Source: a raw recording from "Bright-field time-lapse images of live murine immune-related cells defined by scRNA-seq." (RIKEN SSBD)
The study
The depositors filmed single live mouse cells in bright field, then isolated each with an automated cell picker and profiled it by single-cell RNA sequencing, which gave its type. One set covers three cell lines (T cell, leukemia, hematopoietic progenitor); another covers primary blood CD4+ T, CD8+ T and B cells.

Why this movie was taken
It is one of many recordings made to pair a cell's live appearance with its sequencing-defined type; it was not chosen for any event. This cell was assigned to the leukemia line; the lines were apparently imaged as a mixture (inferred from the file name). No treatment, stimulus or control is recorded; medium, temperature and substrate are unknown. Greyscale transmitted light, Nikon Ti2-E, 20x objective, one focal plane; no marker, and brightness is optical contrast that depends on focus. 30 frames, 1 min apart, 0 to 29 min. The field is a 32 x 32 µm crop, enlarged 4x to 0.08 µm per pixel, with fixed contrast and no frames dropped or averaged. The crop appears re-centred on the cell in each frame (inferred), so travel across the dish cannot be read.

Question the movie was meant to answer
What do the outline, surface and internal texture of this cell look like over 29 min, and do they change?

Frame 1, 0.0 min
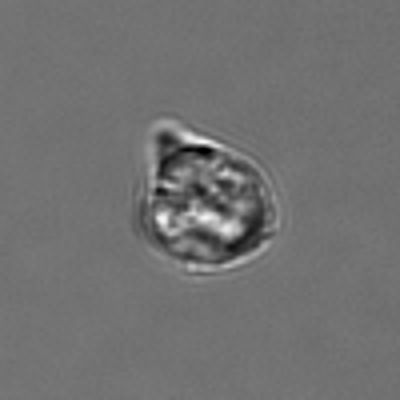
This is a single mouse leukemia-line cell, a blood-lineage cell that normally grows in suspension or only loosely attached. In such cells a thin actomyosin cortex under the membrane pulls the body toward a sphere. Where the cortex weakens or detaches, pressure can push out a bleb, and where actin polymerises against the membrane, the cell can extend a pseudopod or uropod. Inside, a large nucleus usually leaves only a narrow rim of cytoplasm for mitochondria, vesicles and granules. The recording asks whether this outline and interior hold steady or remodel over half an hour without any known stimulus.

At the start the cell is intact and polarised: its body, roughly 11 µm across, is drawn out on one side into a single blunt cone about 2 µm long. The cone's straight flanks suggest a membrane held under tension by an actin-supported protrusion or a point of adhesion, more than a spherical bleb, though one frame cannot tell whether it is extending, retracting or anchored. The rest of the margin is smooth. The coarse interior probably combines nuclear chromatin with organelles, but without a marker, and with contrast that depends on focus, I cannot draw a nuclear boundary. Nothing here indicates division or death.

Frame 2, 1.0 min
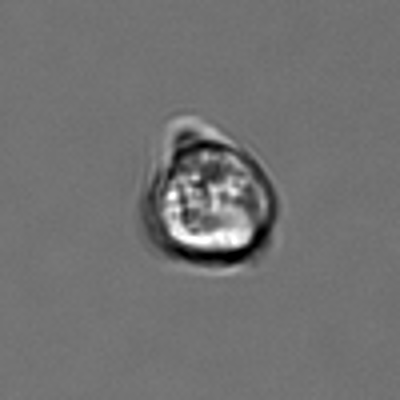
The cell swings its body sideways about its single protrusion, which stays where it was. The faint fixed texture of the background shows how far the crop has moved (assuming it marks the dish and the stage held still). Read against it, the cone's tip keeps its place to within about 0.6 µm, while the body's centre shifts about 1.2 µm to one side. This favours the cone being an anchored point over one that is extending or retracting. The cone is still about 2 µm long but has a broader, rounder tip. It now sits closer to the body's midline, with a shoulder bulging out beside its base where the flank had run straight, as expected if the body pivots beneath it; cortical actomyosin contraction could round the body too. Coarse granular material remains behind a dark boundary at the cone's base, so the protrusion probably contains few large organelles, as a uropod, an actin-rich pseudopod or a bleb could.

The darker rim and bright basin inside the body fit a change in focal height, from focus drift or the body rising, so they do not establish that organelles or chromatin have rearranged.

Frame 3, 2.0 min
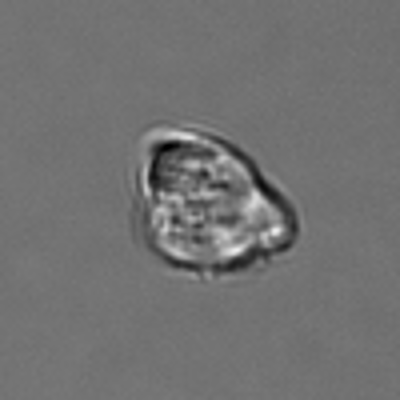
The cell swings back the other way about the same fixed pole and changes shape in one minute, which weakens the idea that it was simply rounding up. Against the background, the body's centre shifts about 2 µm while the pole's tip stays within about 0.6 µm of its place. The narrow cone is now a broad, blunt end with granular material close behind the margin, as if the body had flowed up into an anchored protrusion and widened it. Roughly opposite, on the side the body swung toward, a new lobe about 3 µm across bulges out, set off from the body by a concave flank and a notch, so the cell is now about 12 to 13 µm long from pole to opposite margin, or some 14 µm to the lobe's tip.

This fits actomyosin squeezing cytoplasm along a new axis, away from a uropod-like anchored pole, but neither end is leading yet because the cell has gained little ground. Bright granules in the lobe suggest it contains organelles, unlike a fresh, clear bleb. Tiny projections near the notch and along the adjacent margin could be microvilli or retraction fibres. The softer internal contrast partly reflects focus.

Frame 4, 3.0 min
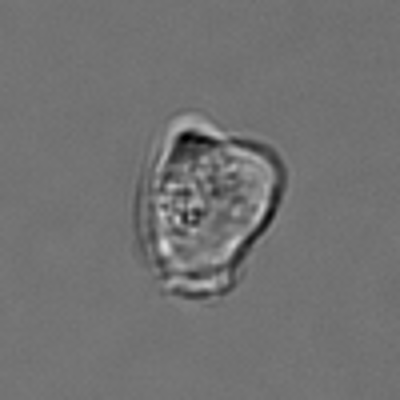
The cell keeps remodelling quickly while it pivots again about its fixed pole. Within a minute the body's centre swings back by about 2.5 µm, yet the cone's tip moves less than 1 µm. The granule-bearing lobe is no longer a separate bulge, the concave flank beside it has swelled into a broad, smooth shoulder, and the body is now about 14 µm long. On the side the body swung toward, away from the cone, a flat-topped cap has appeared, roughly 5 µm wide and 2 µm deep, with a dark line across its base and almost no granules. A clear cap in front of an organelle boundary suggests an actin-rich pseudopod that excludes organelles, or a bleb over detached cortex; its flat, broad shape slightly favours the pseudopod. The pole has narrowed again into a blunt cone, so the cell remains bipolar.

The swing and the two new outgrowths, lobe then cap, point to a cell probing on alternate sides of an anchored rear. A rigid roll would not do this, since the lobe's granules are not in the cap. Granules now cluster along one flank beside a smoother region, possibly nucleus, but sharper focus could contribute.

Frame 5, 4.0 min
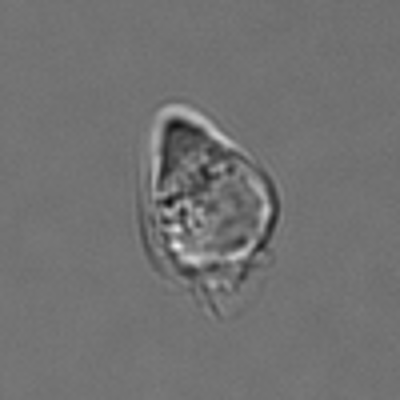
The cell sharpens its two-ended shape, and the ends now look different in kind. The flat cap has given way within a minute to a ragged fringe of thin, pointed projections, the longest reaching about 3 to 4 µm, with a faint veil between some of them. Against the background, the longest tips lie about 2 to 3 µm beyond the cap's former edge, so they reach onto new ground; retraction fibres left by a withdrawing margin would stop at or inside that edge. A bleb would stay smooth and rounded, so this strengthens the case for actin there: probably a thin ruffling sheet stiffened by filament bundles. In neutrophil-like HL-60 leukemia cells, most sheet-like pseudopods end by collapsing into a tangle of filopodium-like lines [PMC5614560], so the fringe may be a sheet already breaking up.

At the other end, whose tip has hardly moved, the cell body has been drawn into a larger, straight-sided cone as the neighbouring shoulder flattened, which fits cortical contraction. A smooth, rounded region about 5 µm across now lies nearer the fringe, bordered by granules along one flank and toward the cone; it is probably the nucleus. In migrating leukocytes the nucleus often sits ahead of a contractile uropod, so the fringe may be the front, but the cell has not yet moved off behind it.

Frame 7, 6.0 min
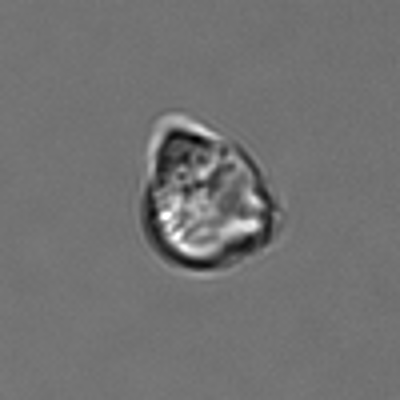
The cell takes back its fringe and draws into a shorter, rounder body, while the cone end changes shape without shifting place. After one minute the thin projections had shrunk to stubby ruffles. By 6 min that end is a smooth, convex margin, with only a notch and a fine spike about 1 µm long on the neighbouring flank. End to end, the cell has shortened from about 16 to 12–13 µm, and between 5 and 6 min its centre slips about 0.7 µm back toward the cone. Actin disassembly at the fringe together with cortical contraction could do this. The cell has gained almost no ground since the start, so the fringe was a probe rather than a lasting front.

At the opposite end, a nearly granule-free knob stood ahead of a dark arc at 5 min; now a broader cone has granules close behind its margin. The cone's tip has stayed within about 0.6 µm of one spot since the recording began, so the knob was not pulled in. The body probably slid back up against an anchored tip and filled it, much like the first cone by 2 min. The probable nucleus remains on the same flank. The heavier rim may partly reflect the body rising or focus drift.

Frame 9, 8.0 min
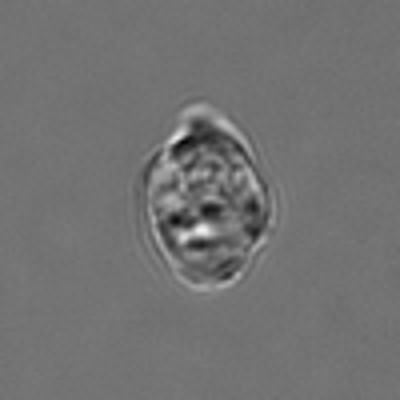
The cell draws away from its anchored cone pole, then lengthens at the other end too. By 7 min a narrow knob about 3 µm long had re-formed at the pole, nearly free of granules and with a dark arc across its base, much as at 5 min. Its tip is still within about 1 µm of where it has been all along, while the body's centre has shifted about 1.5 µm, partly away from it. The knob therefore probably appears when the body pulls off a held tip and leaves a membrane stalk too narrow for organelles, more than by actin or pressure pushing it out. Now it is shorter and merges into wider shoulders. This repetition at one pole suggests lasting polarity, with a uropod stretched and relaxed as the likeliest cause.

The opposite end, still broadly rounded at 7 min, has tapered within a minute into a blunt, smooth lobe with a notch beside it. The cell is now about 15 µm long and slightly narrower, which fits contraction around its middle pushing cytoplasm toward the free end.

The body's heavy rim has thinned while the knob keeps its halo, so the body may have flattened or changed height. Focus drift could contribute, and I can no longer trace the probable nucleus or read the dark internal patches as moved organelles.

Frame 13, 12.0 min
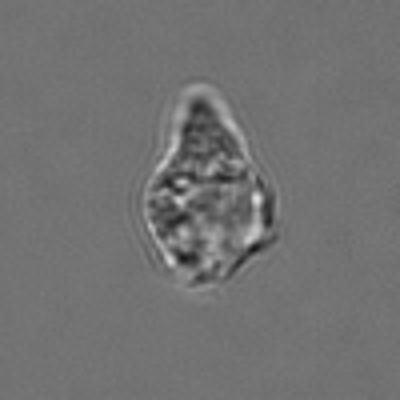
The cell starts to crawl, with its ruffling end in front and its cone trailing. From 8 to 12 min the body's centre advances about 5 µm directly away from the cone, roughly 1.3 µm per minute, after eight minutes of pivoting on the spot. The cone's tip, nearly still until now, follows by about 4 µm, so its hold on the dish has probably loosened or begun to slide.

From 8 to 10 min the knob stays nearly granule-free ahead of a sharpening dark arc. By 11 min the arc is gone and fine-textured cytoplasm fills a broad cone, now about 6–7 µm long with concave flanks. That shape suggests a contracting cortical neck, and with the cone at the rear of a moving cell a uropod is likelier than a bleb. In T cells, Rho signalling supports both uropod extension and release of the rear [PMC2808253]; whether it acts here is a guess.

The leading end throws out a thin, branched projection about 3 µm long at 10 min, replaces it with broad lobes by 11 min, and now carries pointed folds along one flank. These fit actin-driven ruffling at a working front, with which the earlier fringe at this end now also fits. A smoother region about 5 µm across, bordered by granules, reappears ahead of the cone and is probably the nucleus, though focus may have helped reveal it.

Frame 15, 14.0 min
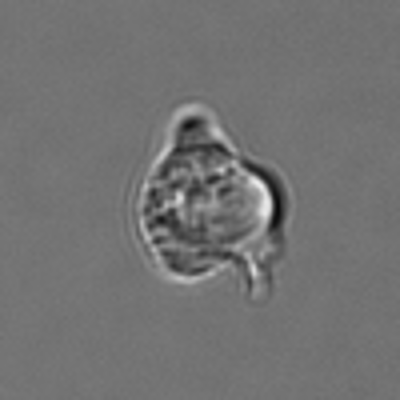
The cell pauses, draws its front back and rounds up, then throws out new membrane on one side. Between 12 and 13 min the margin opposite the cone retreats about 1.5–2 µm, while the cone's tip stays almost where it was. The cone shortens to about 4–5 µm by 13 min as shoulders swell at its base, then to about 3 µm, with the dark arc again separating a nearly granule-free knob from the granular body. This is roughly the reverse of the filling seen at 11 min. The rear pole therefore persists while its contents come and go, probably as cortical contraction shifts cytoplasm to and from a slow-moving tip.

The pointed folds are replaced by a smooth, thick-edged margin at 13 min. By 14 min a crescent about 1.5 µm deep lines the flank, and a finger about 4 µm long and 2 µm wide has emerged where it ends. The pair could be an actin-rich sheet curling into a fold. The crescent pairs a dark outer band with a bright inner one, however, as the rims of the rounded body did at 1 and 6 min, so it may be mainly a steep or raised margin, or a shallow bleb. The smooth, probably nuclear region lies against this flank, with granules mostly on the other side.

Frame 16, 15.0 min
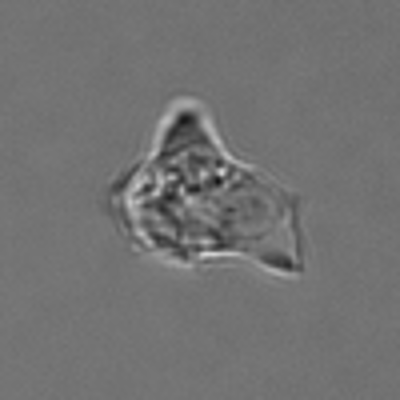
The cell spreads a thin, angular sheet from the flank that carried the crescent and finger a minute ago. Both are gone, replaced by a nearly granule-free skirt about 2–4 µm deep, with a straight outer edge about 6 µm long ending in two sharp corners. Low contrast and angular shape fit an actin-rich lamella stretched between stiff bundles or adhesion points. The finger probably unfolded into the sheet's thicker, darker corner, although separate retraction and regrowth could fit in one minute.

The heavy edge contrast beside the nucleus has vanished, suggesting that this side has flattened, though focus may contribute. The smooth, probably nuclear oval now lies just behind the sheet, with granules gathered toward the cone and far flank. The cone has lengthened again to about 4 µm, its tip still clear of granules.

The sheet points well off the line of travel: in this minute the cone's tip and the body's centre each advance about 1 µm straight along the cone's axis rather than toward the sheet. The cone therefore still behaves as the rear, while the sheet is probably a sideways probe, a possible turn not yet taken. A faint fringe on the far flank shows that protrusion is not confined to one side.

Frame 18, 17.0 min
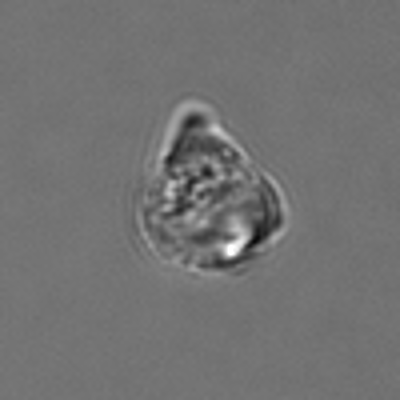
The cell pushes its body into the newly spread sheet, then abandons that extension within a minute. By 16 min the angular skirt has become a thick lobe about 6 µm wide, reaching slightly farther than the sheet had. Textured cytoplasm now fills much of the former clear zone, with the smooth, probably nuclear region at its base. Actin probably opened the space and contraction behind it drove cytoplasm in. A thin, curved membrane loop beside the lobe may be a ruffle edge or a retraction fibre.

By 17 min the lobe and loop are gone and the cell is a compact pear, about 13 by 11 µm, its centre back within 0.5 µm of where it was at 15 min. The lobe thus carried the cell nowhere, probably because cortical tension outpaced adhesion. Short life alone does not require poor grip, since in HL-60 leukemia cells sheet-like pseudopods last only about a minute on glass or in collagen [PMC5614560]. A dark crescent with a bright patch behind it marks that flank, perhaps folded or steep membrane, though focus contributes; the nuclear outline is no longer clear.

The cone persists, broader on one side, with its tip granule-free, and it has crept forward by less than 1 µm. The rear is therefore more stable than any front, and the turn offered by the sheet was not taken.

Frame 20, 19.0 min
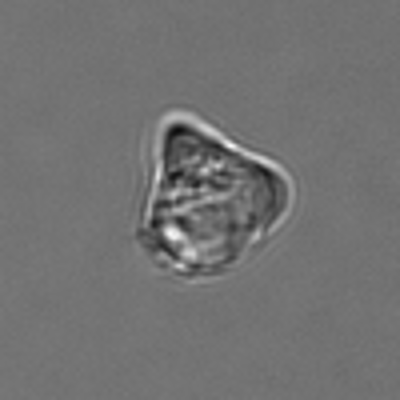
The cell moves its protrusive activity to new parts of its margin, turning from a pear into a three-cornered shape. By 18 min the dark crescent and bright patch have gone and the body is a smoother oval, ragged only opposite the cone. A minute later, a broad, nearly granule-free lobe about 3 µm deep bulges from the flank beside the cone. The margin between cone and lobe is drawn slightly concave, probably a cortex under tension between two pushed-out or anchored corners. The lobe's smooth outline fits a blunt pseudopod or a broad bleb.

A new dark stripe with a bright patch behind it marks the far side of the base. Its disappearance and return elsewhere favour a transient membrane fold, although the cell could have rolled about the cone's axis; the granules staying on their side argue mildly against that.

The cone broadens and granules approach its tip, so cytoplasm is probably refilling it. The smooth, probably nuclear region reappears, about 5 µm across, with granules between it and the cone.

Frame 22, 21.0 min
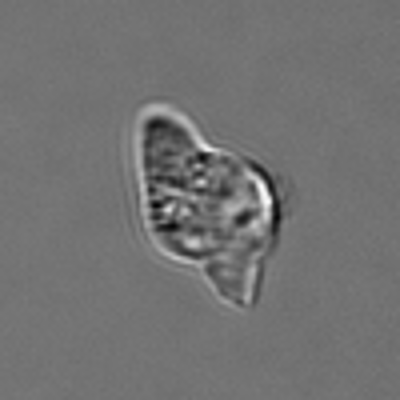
The cell swaps side lobes for a long axis and moves off again, with its cone behind and a thin protrusion in front. Between 19 and 21 min the body's centre advances about 3 µm, mostly in the last minute, while the cone's tip follows by only about 1.5 µm, so the cell lengthens to about 16–17 µm. By 20 min the 19 min lobe has merged into a convex flank, while a blunt lobe swells on the opposite side and a ragged fringe about 3 µm deep appears opposite the cone. A minute later that second lobe is gone, its flank nearly straight, and the fringe has given way to a nearly granule-free, tapering sheet about 4 µm long with one thickened edge. The sheet's tip lies farther out on the dish than the fringe did, so actin probably extended it, consolidating the ruffles into a sheet with a folded or bundled edge, rather than membrane merely being left tethered.

The cone is drawn out again, with a concave neck on one side, fine-textured contents and granules behind, as expected when the body pulls ahead of a rear that still holds.

The dark stripe and bright inner band outline the second lobe, then move to the other flank. This suggests raised or tilted margins, perhaps with rocking, rather than the fold I favoured at 19 min. The probable nucleus is no longer distinct.

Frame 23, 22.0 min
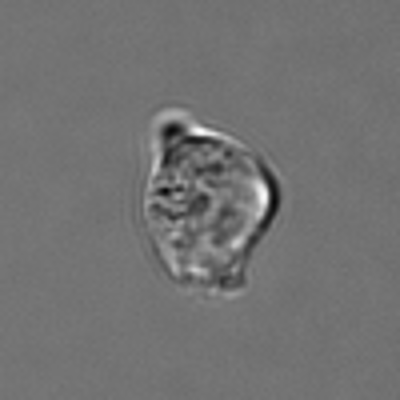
The cell fills out its front and pulls in its rear, shortening from about 16–17 to 14–15 µm within a minute. The cone's tip advances about 1 µm, and the broad cone is reduced to a small, nearly granule-free knob about 2 µm across, while the concave neck beside it has swelled into a convex shoulder. This resembles the draining seen from 12 to 14 min, but faster, and now the tip itself comes forward, as when a uropod retracts and squeezes its contents into the body.

At the other end, the tapering sheet has been replaced by a blunt, ragged end about 5 µm wide, with textured cytoplasm close behind its margin. The sheet's outermost tip has drawn back by about 1 µm, but the body margin beside it has moved forward over about 2 µm of dish, so the body flowed into much of the space the sheet opened, as at 16 min. Extension at 21 min followed by front filling and rear retraction makes one crawling step, this time along the line of travel, although the centre gains only about 0.6 µm in this minute.

The dark-edged flank stays put and becomes more angular, so this margin is probably still raised or steep. Granules lie mainly on the far flank; the nucleus has no clear outline.

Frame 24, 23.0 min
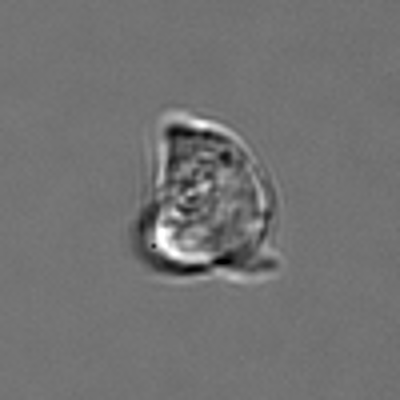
The cell pauses in its advance and withdraws its ragged front, its body shortening from about 14–15 to 12–13 µm, leaving out a finger, while its cortex rounds out one side of that end. Its centre and cone tip each move only about 0.5 µm in this minute, and the front margin draws back by about 1 µm, so the crawling step of 22 min is not followed directly by another. The ragged margin is replaced by a smooth, convex bulge. Beside it a low, nearly granule-free strip ends in a finger about 2–3 µm long, probably grown from the dark corner seen at 22 min, though a retracting ruffle tethered at its tip would look the same. The cone's knob has merged into an angular corner with one straight flank, and since its tip has barely shifted, the body has probably swelled up into it, as it did at 6 min.

The strong dark-and-bright edge has left its flank for the new bulge. A raised margin probably moved there as the cell rocked or contracted; focus drift alone would hardly shift it to another side. A dark granule near the convex flank keeps its place, which argues against a large roll. Other granules gather in a central band, with a smoother, possibly nuclear region toward that flank.

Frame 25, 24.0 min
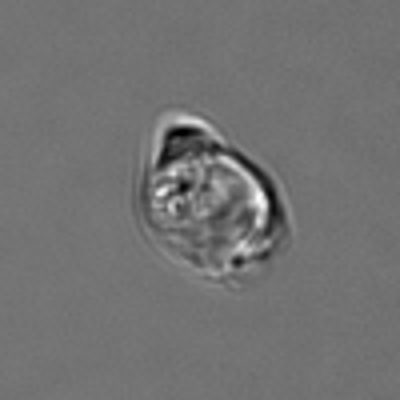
The cell shifts bodily forward and re-forms its cap at the old cone pole as the rear comes with it. In one minute the pole's tip and the body's centre both advance about 2.5 µm along the cell's long axis, the tip's largest step so far, and the margin opposite reaches about 2 µm or more onto new ground. After a pause at 23 min this looks like the release of an adhesive rear followed by contraction. In T cells, disassembly of integrin adhesions at the trailing edge is what lets the rear go [PMC2994845]; here no adhesion is seen directly. The angular corner has become a blunt, nearly granule-free cap, about 4–5 µm wide and 3 µm deep, with granular cytoplasm stopping sharply at its base, as if contraction cleared organelles from the pole.

The bulge, left on the side away from the new direction, has flattened into a smooth flank. The finger is gone, leaving a faint, ragged margin opposite the cap that is probably low ruffles. The steep, raised edge has switched to the formerly thin-edged convex flank. Granules now crowd the other flank, beside a smoother, probably nuclear region, and the dark granule I used as a landmark has left its place. A partial roll could do this, but internal flow during a fast forward shift, or a focus change, could do the same.

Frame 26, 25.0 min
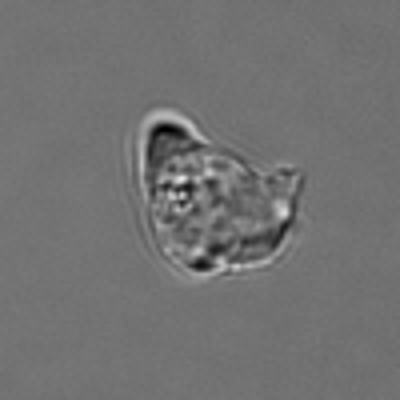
The cell spreads a broad new lobe from the end away from its cap and keeps moving that way. The lobe is about 7 µm wide and 4 µm deep, with fine-textured contents, few coarse granules and a thin, ragged corner beside a smoother edge. Its outer margin lies about 3 µm beyond the faint ruffled margin of a minute ago, while the body's centre advances about 2.5 µm and the cap's tip almost 2 µm, so this is protrusion with the rear in tow, not a rearrangement on the spot. The angular corner favours actin-driven spreading over a simple bleb, with cytoplasm probably following behind. The flank between cap and corner has turned from convex to concave, as expected of cortex drawn taut between the front and a rear that drags slightly.

The cap holds its size and still excludes granules, so the rear keeps its form while it moves and the front remodels.

The steep, raised edge has vanished from the convex flank, probably because that side flattened as it spread. The granule cluster keeps its flank, arguing against another large change in the cell's orientation; the moving edge alone is weak evidence for rolling. The nucleus cannot be separated from the lobe's smooth base.

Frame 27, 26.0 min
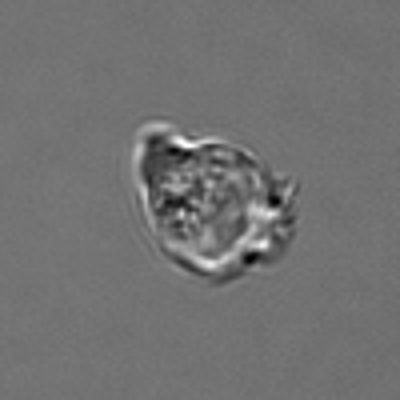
The cell keeps advancing while the thin edge of its new lobe crumples into a fringe. Against the background, the body's centre and the cap's tip both move forward about 1.8 µm, and the fringe reaches some 1–2 µm beyond the lobe's former edge. A bright, curved border now bounds a rounder body, lying at or within about 1 µm of where the lobe's margin had been. The body has therefore not drawn back from the lobe; its rear has caught up and its contents have filled most of the lobe's ground. Beyond the border lies a ragged strip about 3 µm deep, with pointed folds and two dark spots at its base, probably actin-rich membrane buckling into ruffles, much as sheet-like pseudopods of HL-60 leukemia cells collapse into filopodium-like tangles [PMC5614560]. Fibres left behind by a retreating margin would not extend past it.

The flank beside the cap, concave a minute ago, now bulges and meets a smaller cap at a sharp notch, as if displaced cytoplasm had refilled that side. The cap still excludes most granules.

The raised edge is back on the opposite flank while the granule cluster keeps its side, so this margin probably steepened as the body contracted, without a large roll; focus may contribute. A smoother oval behind the fringe, about 5 µm across, is probably the nucleus.

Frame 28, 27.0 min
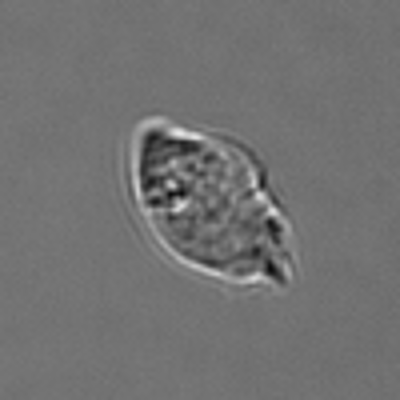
The cell stretches into a smooth, two-pointed spindle as its front runs ahead, lengthening from about 17 to 18 µm including the fringe and narrowing slightly across the middle. The body's centre moves on by about 1.2 µm and the leading corner by about 2 µm or more, while the rear tip follows by roughly 1 µm. The bright border behind the fringe has gone and fine-textured cytoplasm reaches almost to that end, so the body has probably flowed on into the ground the fringe covered a minute ago. The fringe has gathered into a tapered wedge with dark streaks and a pointed tip, as expected of ruffles folding together or membrane pulled taut at a point of grip.

At the other pole the notch has smoothed out and the cap merges into broad shoulders. Granular material now lies closer to its tip, so cytoplasm has probably refilled it, as at 11 and 19 min. Cortical squeezing of the flanks could drive cytoplasm toward both ends.

The steep edge has switched flanks while the granule cluster keeps its side, favouring slight rocking or local flattening over a large roll. The probable nucleus has lost its outline, perhaps partly through focus.

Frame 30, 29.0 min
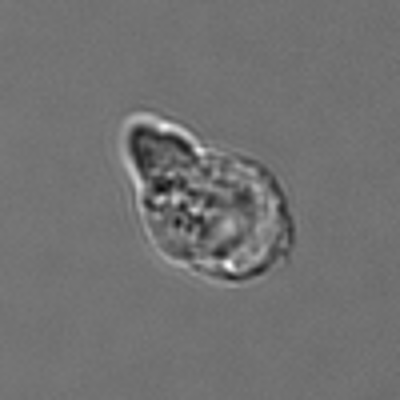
The cell ends the recording in its fastest steady crawl, with a broad, rounded front and its cone trailing behind. From 27 to 29 min the body's centre advances about 6 µm and the cone's tip about 5.6 µm, nearly 3 µm per minute, almost exactly along the cone's axis. By 28 min the tapered wedge has collapsed to a few faint projections at one corner. Beside it a thick-edged shoulder bulges out, leaving a concave flank next to the cone. A minute later the shoulder has merged into a wide, convex margin with a thin, slightly ragged rim and a pale, granule-poor zone behind it, lying on ground the cell had not reached before. Actin-driven spreading probably filled out this front.

The cone is now about 5 µm long above a pinched neck. Granules stop near its base, so the refilling I described at 27 min did not last; a contracting neck probably holds organelles back, as in a uropod.

Over 29 min the outline remodels almost every minute while the cone pole keeps returning and granules stay largely clustered. The cell travels about 24 µm net, some 16 µm of it after 20 min, first pivoting about the cone and then moving away from it. This fits a living cell that crawls by brief fronts behind which one lasting rear is drawn along; neither division nor death is seen.

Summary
This leukemia-line cell first pivots on the spot about a small cone, then crawls away with the cone as its rear. Although each crop is re-centred on the cell, the faint fixed background reveals its path: about 24 µm net in 29 min. Probably, actin pushes out thin, nearly granule-free membrane, and cortical actomyosin then drives cytoplasm into it and draws the rear along. No marker shows either directly.

From 0 to 8 min the cone's tip stays within about 1 µm of one spot while the body swings about 2 µm from side to side, and a fringe comes (4 min) and goes (6 min). From 8 to 12 min the cell advances about 5 µm, trailing a 6–7 µm tail. It then nearly stops (12–20 min), while an angular sheet spreads sideways (15 min), becomes a thick lobe (16 min) and is lost (17 min) without moving the cell. From 20 min it travels about 16 µm in uneven steps, lengthening (21 min), compacting (23 min), releasing its rear (24 min) and stretching to about 18 µm (27 min), and reaches nearly 3 µm per minute at the end. Its rear therefore persists, but its fronts are brief.

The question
The movie answers this well for outline and surface, less so for the interior. The outline changes almost every minute, between compact (6, 17, 23 min) and elongated (21, 27 min) forms. The surface alternates between smooth margins and ruffles, sheets or fingers (4, 15, 23, 26 min). Inside, coarse granules usually cluster between the cone and a smoother, probably nuclear region about 5 µm across (clearest at 12, 15 and 19 min), and the cone's granule content varies (11, 14, 29 min). Without a marker, and with one focal plane, organelle movement cannot be separated from rolling or focus change. One cell cannot define its type's appearance: two others of this line that I compared stayed round for all or much of their recordings, while a third was elongated and motile.

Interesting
1. The cone is an anchored pole early and a trailing rear later. This fits a uropod, whose formation in T cells depends on ezrin-family proteins, Rho-kinase and myosin II [PMC3619129]. I am confident that the tip is nearly still before 8 min and trails afterwards, provided the background marks the dish and the stage did not drift; a round cell of the same line on another plate shifted only 0.6 µm. I am unsure of the cause: adhesion, or a rear that is simply not yet pulled. A flow of medium dragging a tethered cell is less likely, because protrusions reach new ground ahead of the body. Interference reflection with labelled myosin and ezrin, and ROCK inhibition, would test it.

2. A dark arc often separates the cone from granular cytoplasm, and granules come and go behind it. Early on, the bare knob appears as the body pulls off a held tip, and disappears as the body slides back. A contractile neck or dense actin may sieve organelles. Confidence is moderate for exclusion and low for mechanism, since the arc could be an optical edge. Labelled actin and mitochondria in confocal stacks would decide.

3. Thin sheets last only a minute or two, yet those opposite the cone are followed by forward movement (21–22, 25–26 min) while the sideways one is not (15–17 min). HL-60 leukemia sheets also live about a minute and mostly collapse into thin, filopodium-like lines, with or without a surface [PMC5614560], so short life need not mean poor grip. Perhaps the fixed rear decides which fronts succeed. With so few sheets this is tentative; filming many cells every few seconds with labelled actin, and shifting the rear with local ROCK inhibition, would test it.

